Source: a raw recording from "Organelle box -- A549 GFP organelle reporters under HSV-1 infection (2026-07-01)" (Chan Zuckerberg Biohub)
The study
Live A549 human lung adenocarcinoma cells, each well carrying one GFP-tagged organelle marker, were left uninfected or infected with mCherry-tagged herpes simplex virus 1 (HSV-1) at MOI 3 and imaged on a spinning-disk confocal. The collection pairs organelle reporters with label-free phase, a DNA stain and the viral signal.

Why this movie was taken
It is one uninfected control field (well A3; 9 control fields with this marker) for comparison with 16 infected fields (well B3). Top left: GFP-tagged SLC3A2, a plasma membrane marker, as a maximum projection that may not span the whole cell depth. Top right: phase reconstructed from brightfield, one plane. Bottom left: viral mCherry channel, which reports infected cells, one plane; no virus was added here. Bottom right: Hoechst (DNA), one plane. Seven frames, at 0, 3, 6, 9, 12, 15 and 18 h after virus was added to the infected wells; 0.351 µm per pixel. Cells can move, divide or detach unseen between frames. Contrast is fixed, with gamma 0.7 for fluorescence, and the brightest parts can saturate. Bleaching, drift and focus are uncorrected. Fields of one well may overlap and are not independent replicates. The field was not chosen for any event.

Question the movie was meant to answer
Without virus, how do the membrane marker, cell shape and arrangement, and nuclei look over 18 h, if they change at all?

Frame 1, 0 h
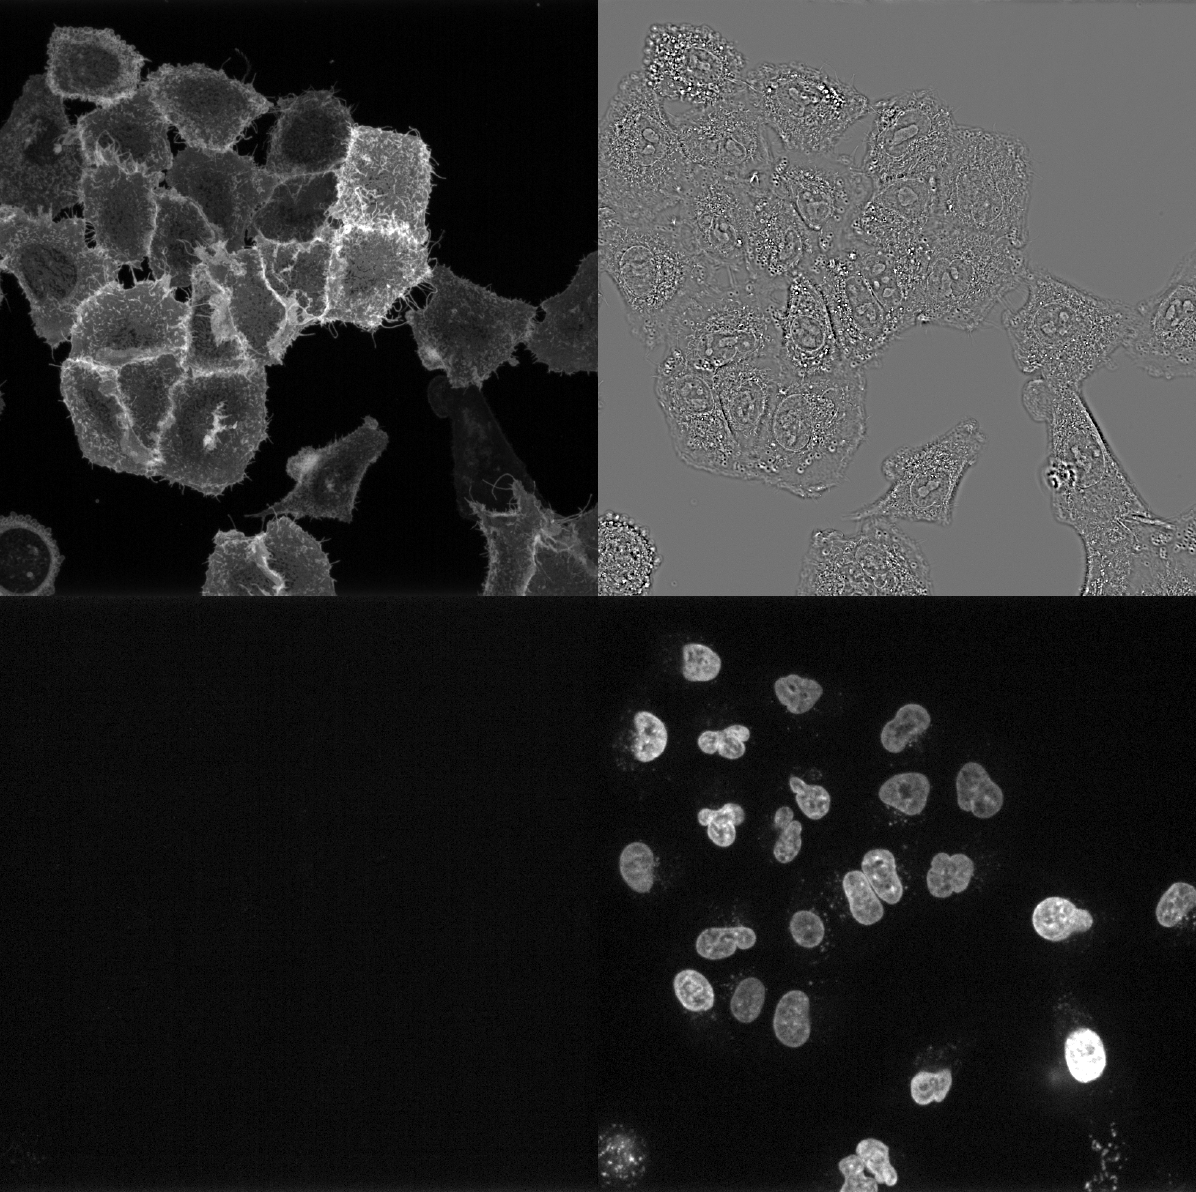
These A549 cells, an epithelial line from lung adenocarcinoma, have joined into a cohesive island, with a few spread or elongated cells outside it. SLC3A2 (CD98 heavy chain) is a single-pass glycoprotein. In other work it carries partners such as LAT1 to the surface for amino acid exchange, and it also binds β1 integrins, linking nutrient supply to adhesion (PMC10562705). Here it coats the whole surface, including short microvillus-like projections and thin fibres at free edges. It is strongest where cells meet, probably because two membranes, and their overlaps and folds, add up in the projection. Two adjoining cells at the island's edge carry much more marker than their neighbours, and one elongated cell outside it has very little, so reporter levels vary before any time has passed.

Most cells are flat and in interphase, with prominent nucleoli in phase. Several nuclei are deeply lobed without virus, an important baseline for judging infected nuclei. The low-marker cell's nucleus is intensely Hoechst-stained, perhaps from more DNA, compaction or greater dye retention. A coarse granular body, probably a dead-cell remnant, already sits on this cell, with only an out-of-focus Hoechst haze. One rounded cell at the field's edge shows Hoechst specks; in so tall a cell the single plane may miss the nucleus and catch cytoplasmic dye, so it may be poorly spread and not dying. The viral channel is essentially dark, as expected. The test is how much this population changes unaided over 18 h.

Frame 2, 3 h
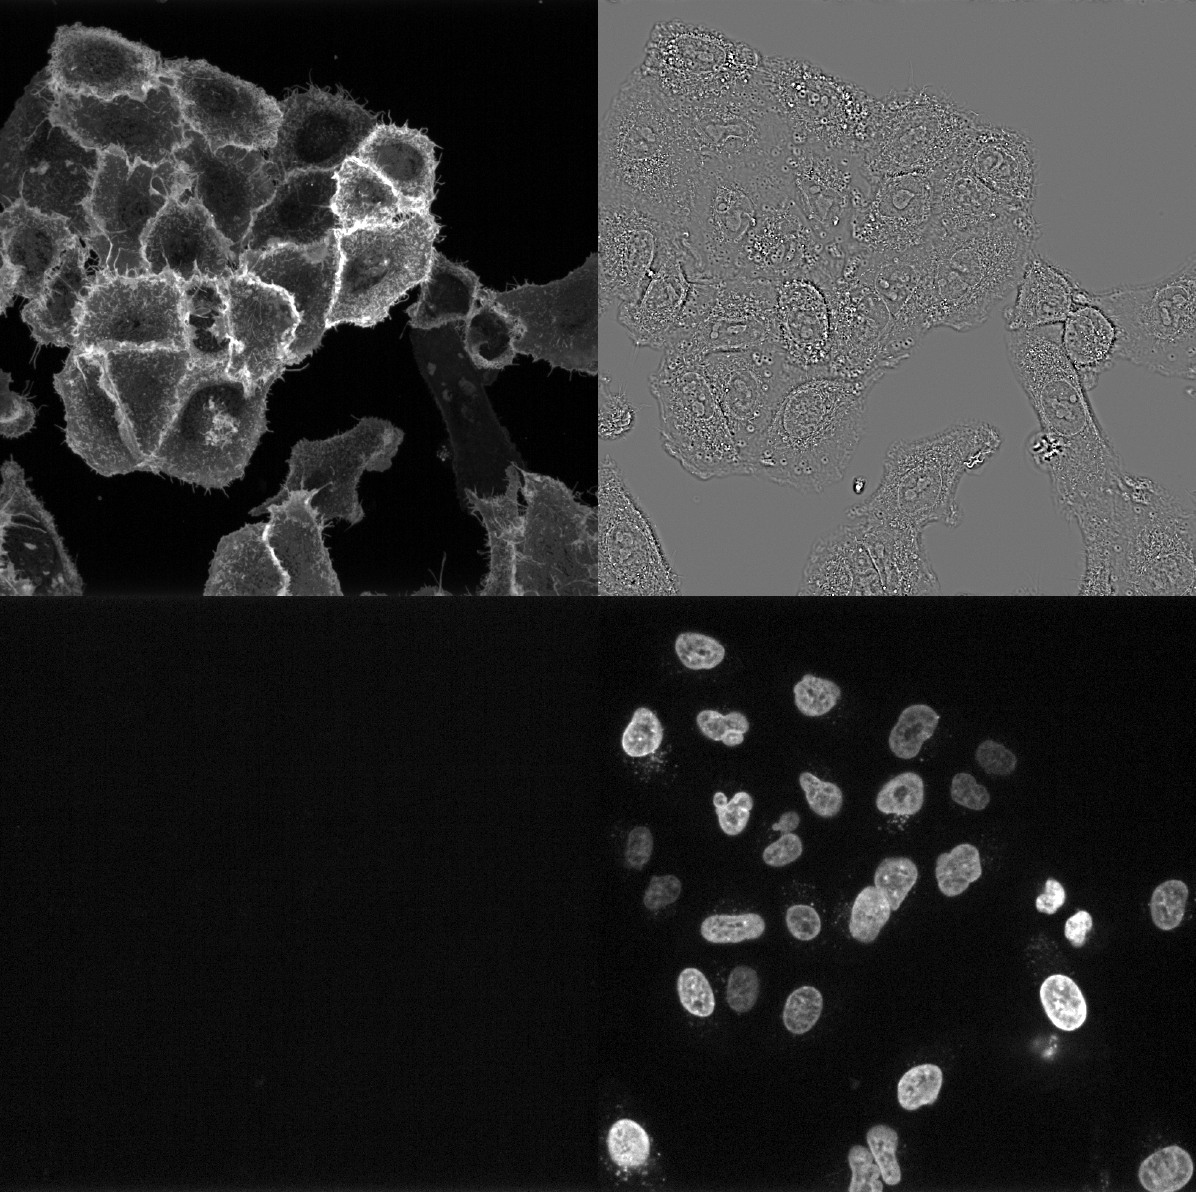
Three cells have divided since 0 h, so the uninfected population is cycling. The upper of the two high-marker cells is now two smaller, adjoining cells that both remain rich in SLC3A2, as expected if division shares out existing membrane. A cell at the island's left side has also been replaced by a pair; both of these pairs have small, dim nuclei, consistent with halved DNA. The spread cell that lay just right of the island, in thin contact with its neighbours, has produced two small cells with compact, bright nuclei, probably more recently out of mitosis, with chromatin still condensed.

Other nuclei have changed outline: a bent nucleus low in the island is now a smooth rod, so some lobing may be reversible, though a single plane can hide lobes. The low-marker cell keeps its intense nucleus, and the granular remnant on it now shows small, partly focused Hoechst fragments. A spread cell with one intact, bright nucleus now lies where the rounded, speckled cell was, and carries similar internal marker patches, so it is probably the same cell, having spread without dying. The viral channel remains dark.

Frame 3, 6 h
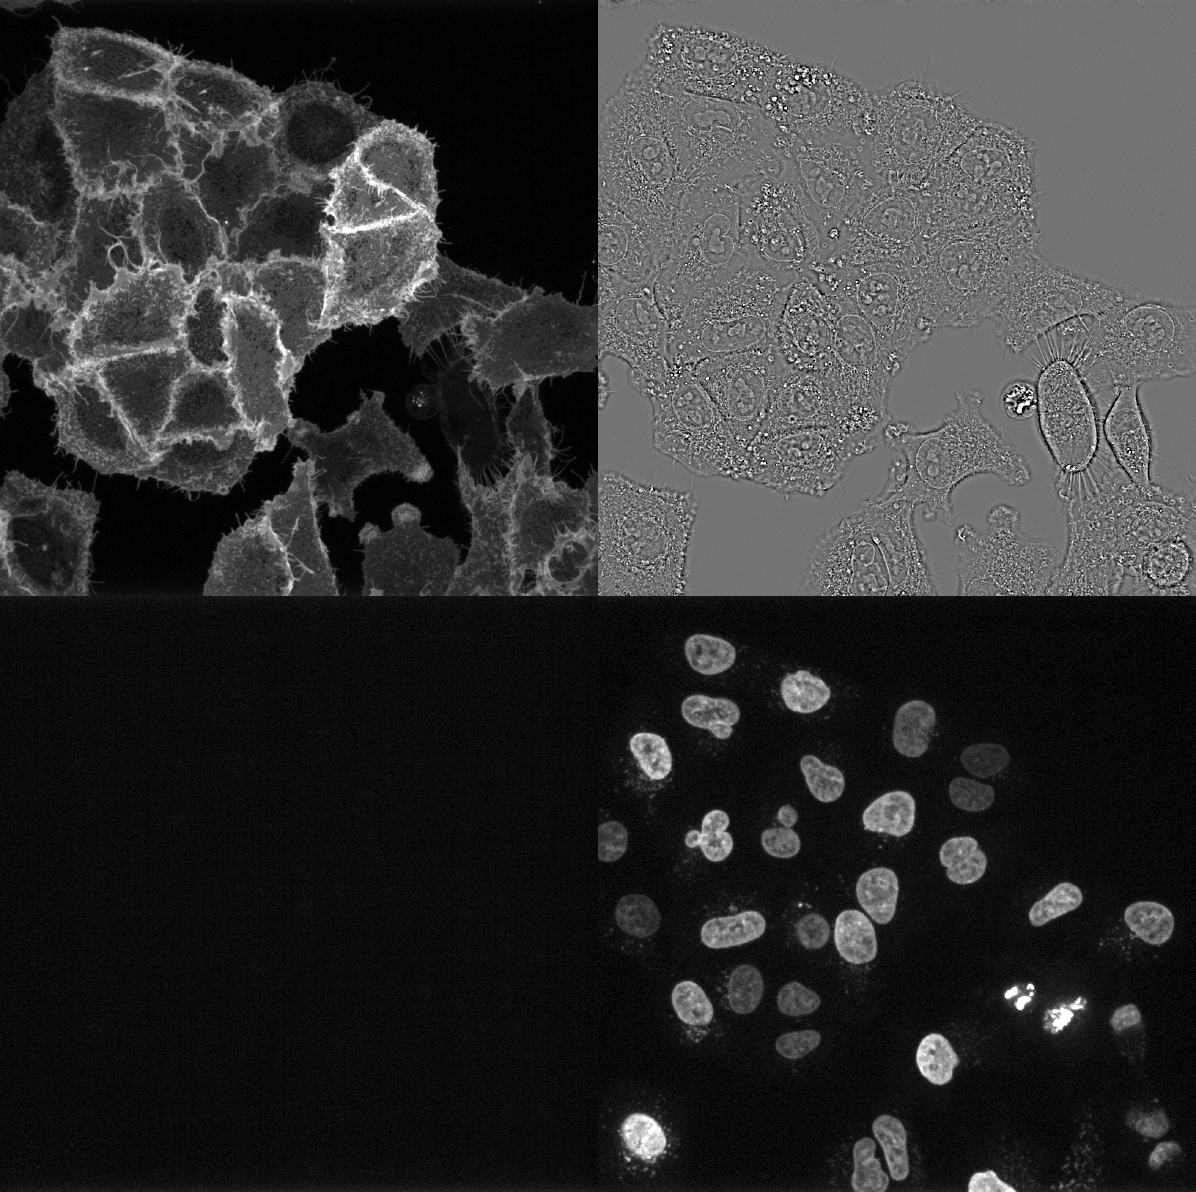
The low-marker cell outside the island has entered mitosis. It has rounded into a smooth oval held to the substrate by radiating retraction fibres, and its nucleus has given way to an irregular, intensely Hoechst-stained cluster, probably prometaphase chromosomes not yet aligned. That favours replicated DNA as part of the reason its nucleus was so bright. The small round body beside it, with granular contents and separate bright Hoechst clumps, is the remnant that has accompanied this cell since 0 h; its clumps are now in the Hoechst plane and look apoptotic.

Low in the island, the cell with the bright SLC3A2 patch has divided into two cells with smaller, dimmer nuclei, and the patch is gone. At the lower right, one large nucleus has given way to two small, dim ones beside a still-rounded cell, probably another division. Earlier daughters are growing back into interphase: the high-marker pair's nuclei have enlarged, and one compact nucleus of the right-hand pair has decondensed in a spread cell. The other may be in the spindle-shaped cell nearby.

Three island nuclei keep strong lobes or small satellites and the lower high-marker cell's nucleus is more deeply notched, without any viral signal.

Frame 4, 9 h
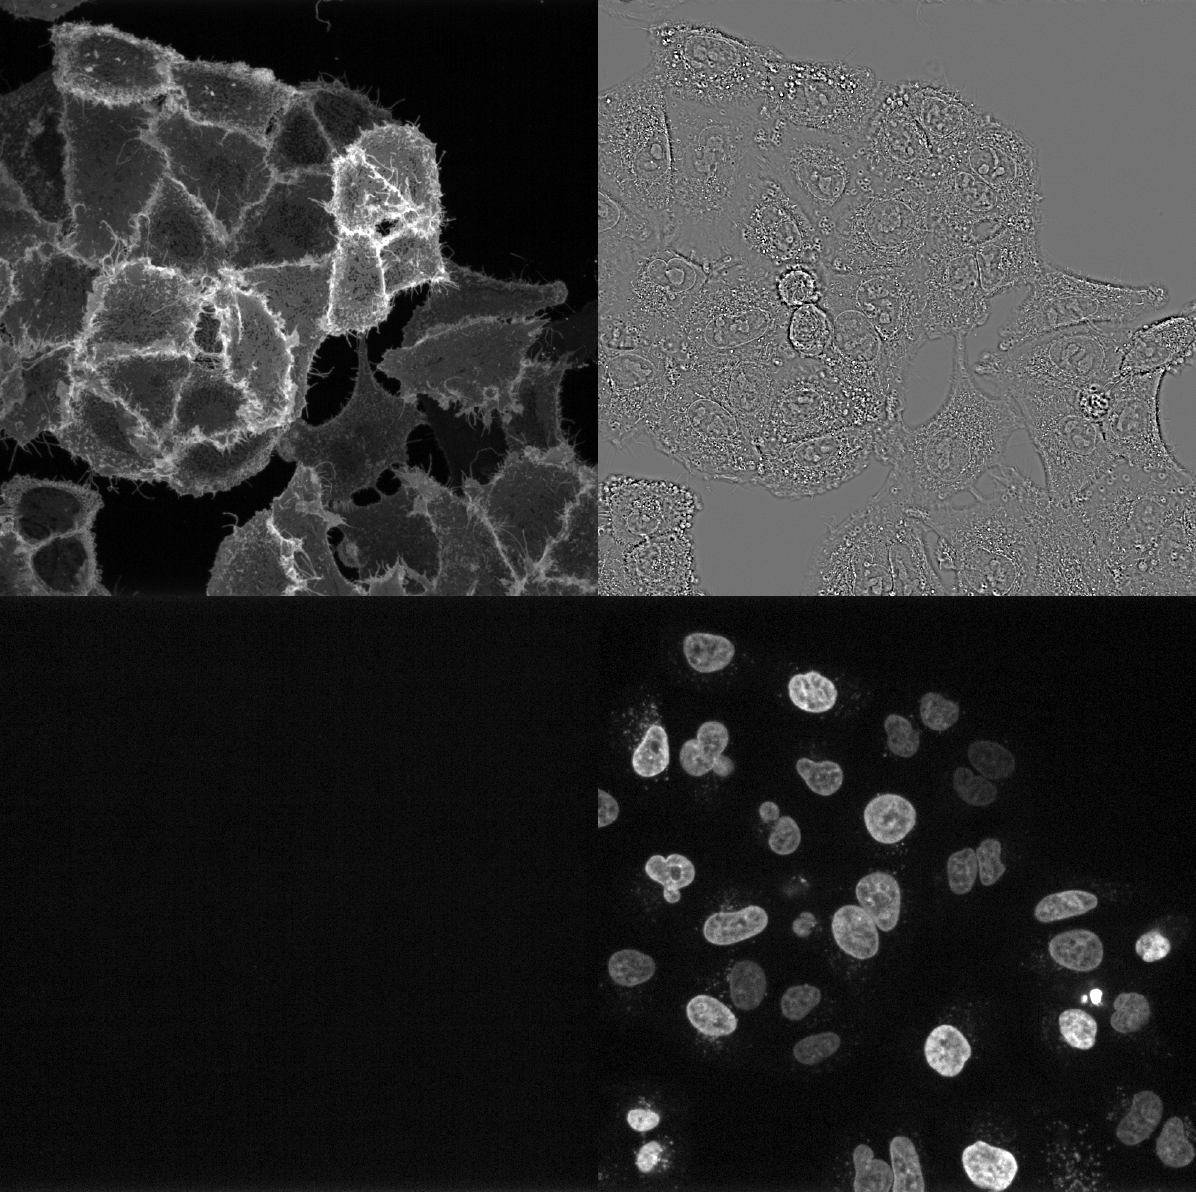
The uninfected population keeps proliferating, with at least four divisions apparently completed since 6 h and a fifth probable. The low-marker mitotic cell has probably finished: two separated cells, both with little SLC3A2 and compact, bright nuclei, now lie where it was. The lower high-marker cell is two SLC3A2-rich cells, and its deeply notched nucleus has given way to two smaller ones, so that notch did not prevent division. A cell on the island's upper edge has also become a pair. The cell apart at the lower left has two small, bright nuclei with a membrane border between them.

The small granular cell wedged inside the island has become two smooth, refractile, similar-sized bodies pressed together, most likely daughters still rounded just after cytokinesis. Only a small lobed nucleus in one and faint Hoechst in the other are visible, but a single plane can miss much of the DNA in rounded cells standing above their flat neighbours. Death by fragmentation is not excluded from this frame alone. Its neighbours remain joined around it.

Outside, a spread cell has extended a long process to the island, narrowing the gaps. The viral channel stays dark.

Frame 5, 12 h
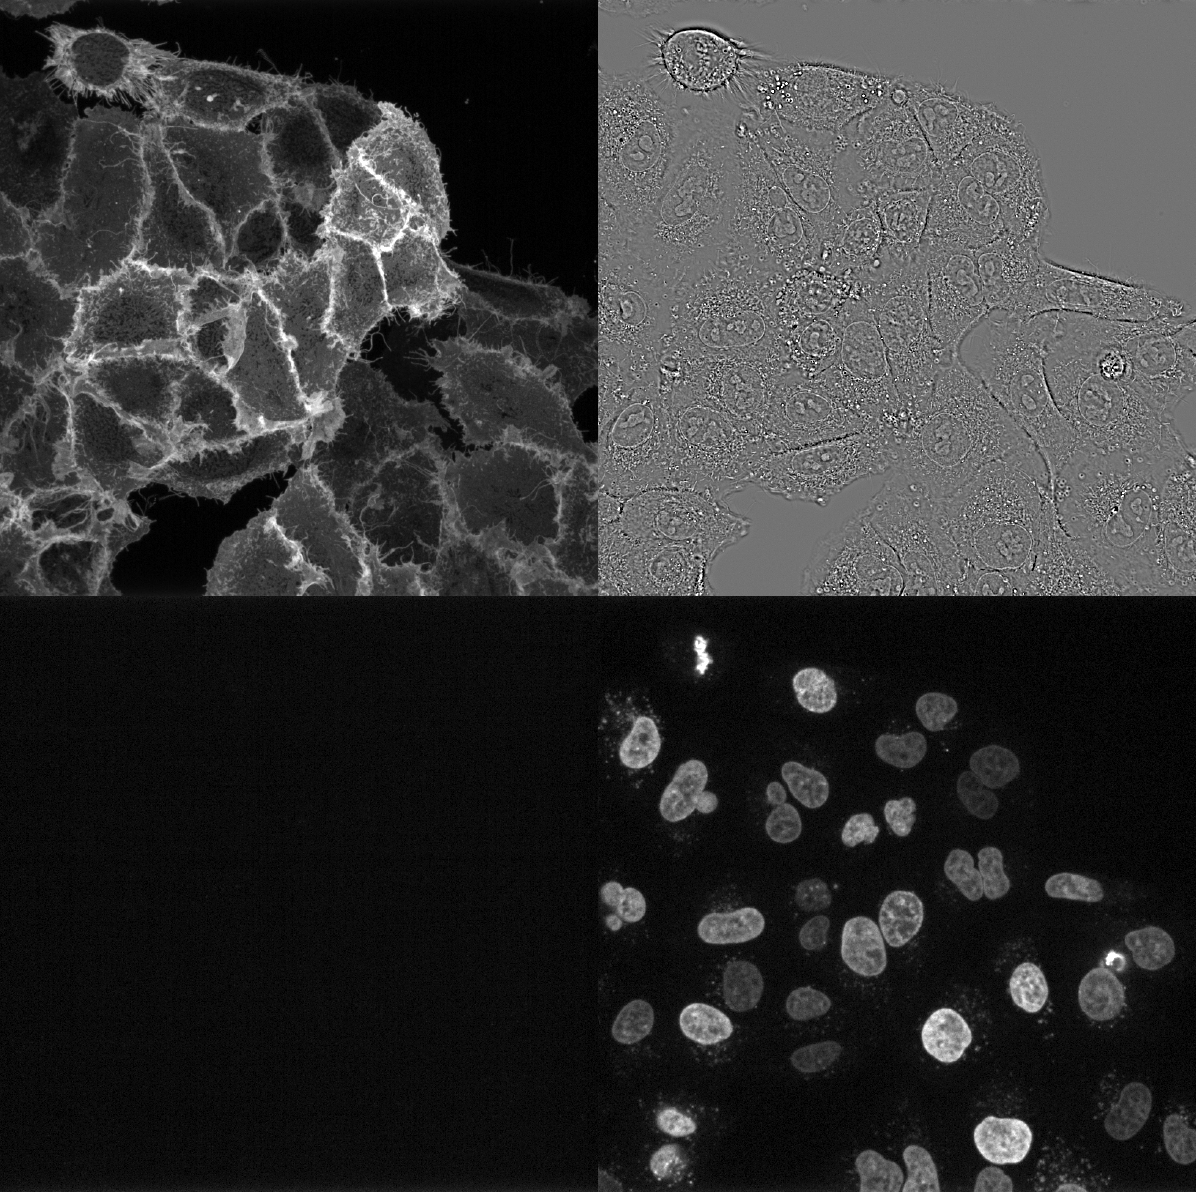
The island is still cycling, and this frame catches two stages of division. The cell at its upper left corner has rounded up, and its chromatin is an irregular, intensely Hoechst-stained bar, most likely a metaphase plate seen edge-on. SLC3A2-coated retraction fibres surround it, marking where the flat cell had been attached. In the island's centre, one large round nucleus has given way to two smaller, lumpy ones in neighbouring cells, probably daughters whose envelopes have re-formed but whose nuclei have not yet smoothed out.

The two refractile bodies wedged inside the island have flattened into two cells with intact, dim nuclei. This supports the division reading: they respread within 3 h, and their whole nuclei now lie in the Hoechst plane.

The lower-left pair is spreading as its nuclei enlarge and dim. On the right, thin, spread cells have closed much of the open space. Three strongly lobed nuclei keep their small satellite lobes, and the viral channel stays dark.

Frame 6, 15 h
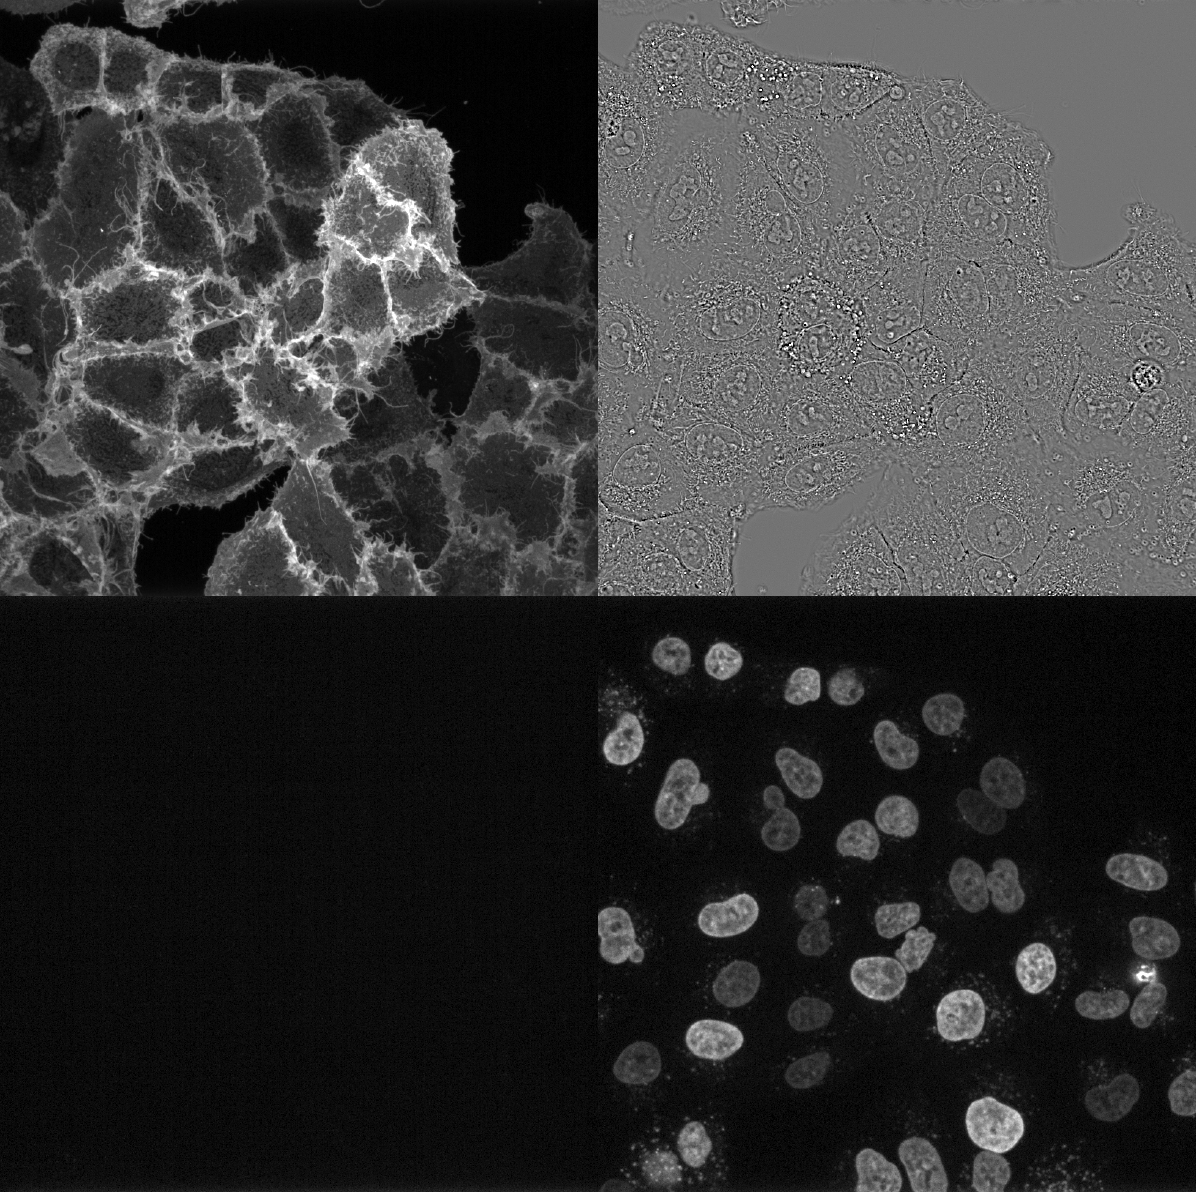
The island keeps growing by division, with three divisions clear since 12 h and a fourth probable. The rounded cell at its upper left corner has finished: two flat cells with re-formed, similar nuclei share an SLC3A2-rich border. This supports the metaphase reading and shows that exit and respreading fit within 3 h. Its neighbour along the edge has also become a pair. In the island's centre, one nucleus has been replaced by two smaller ones, one still lumpy and so probably the newest. On the right, a round nucleus beside the persistent apoptotic remnant has given way to two narrower ones.

The lumpy central daughters from 12 h now have rounder, smoother nuclei, so that irregularity was part of mitotic exit. Older lobed nuclei keep their satellites.

At the right, a cell has spread a broad sheet along the free edge. The dark SLC3A2 patch beside the high-marker cells holds a nucleus and cytoplasm, so it is probably a low-marker daughter, not empty substrate. The viral channel stays dark.

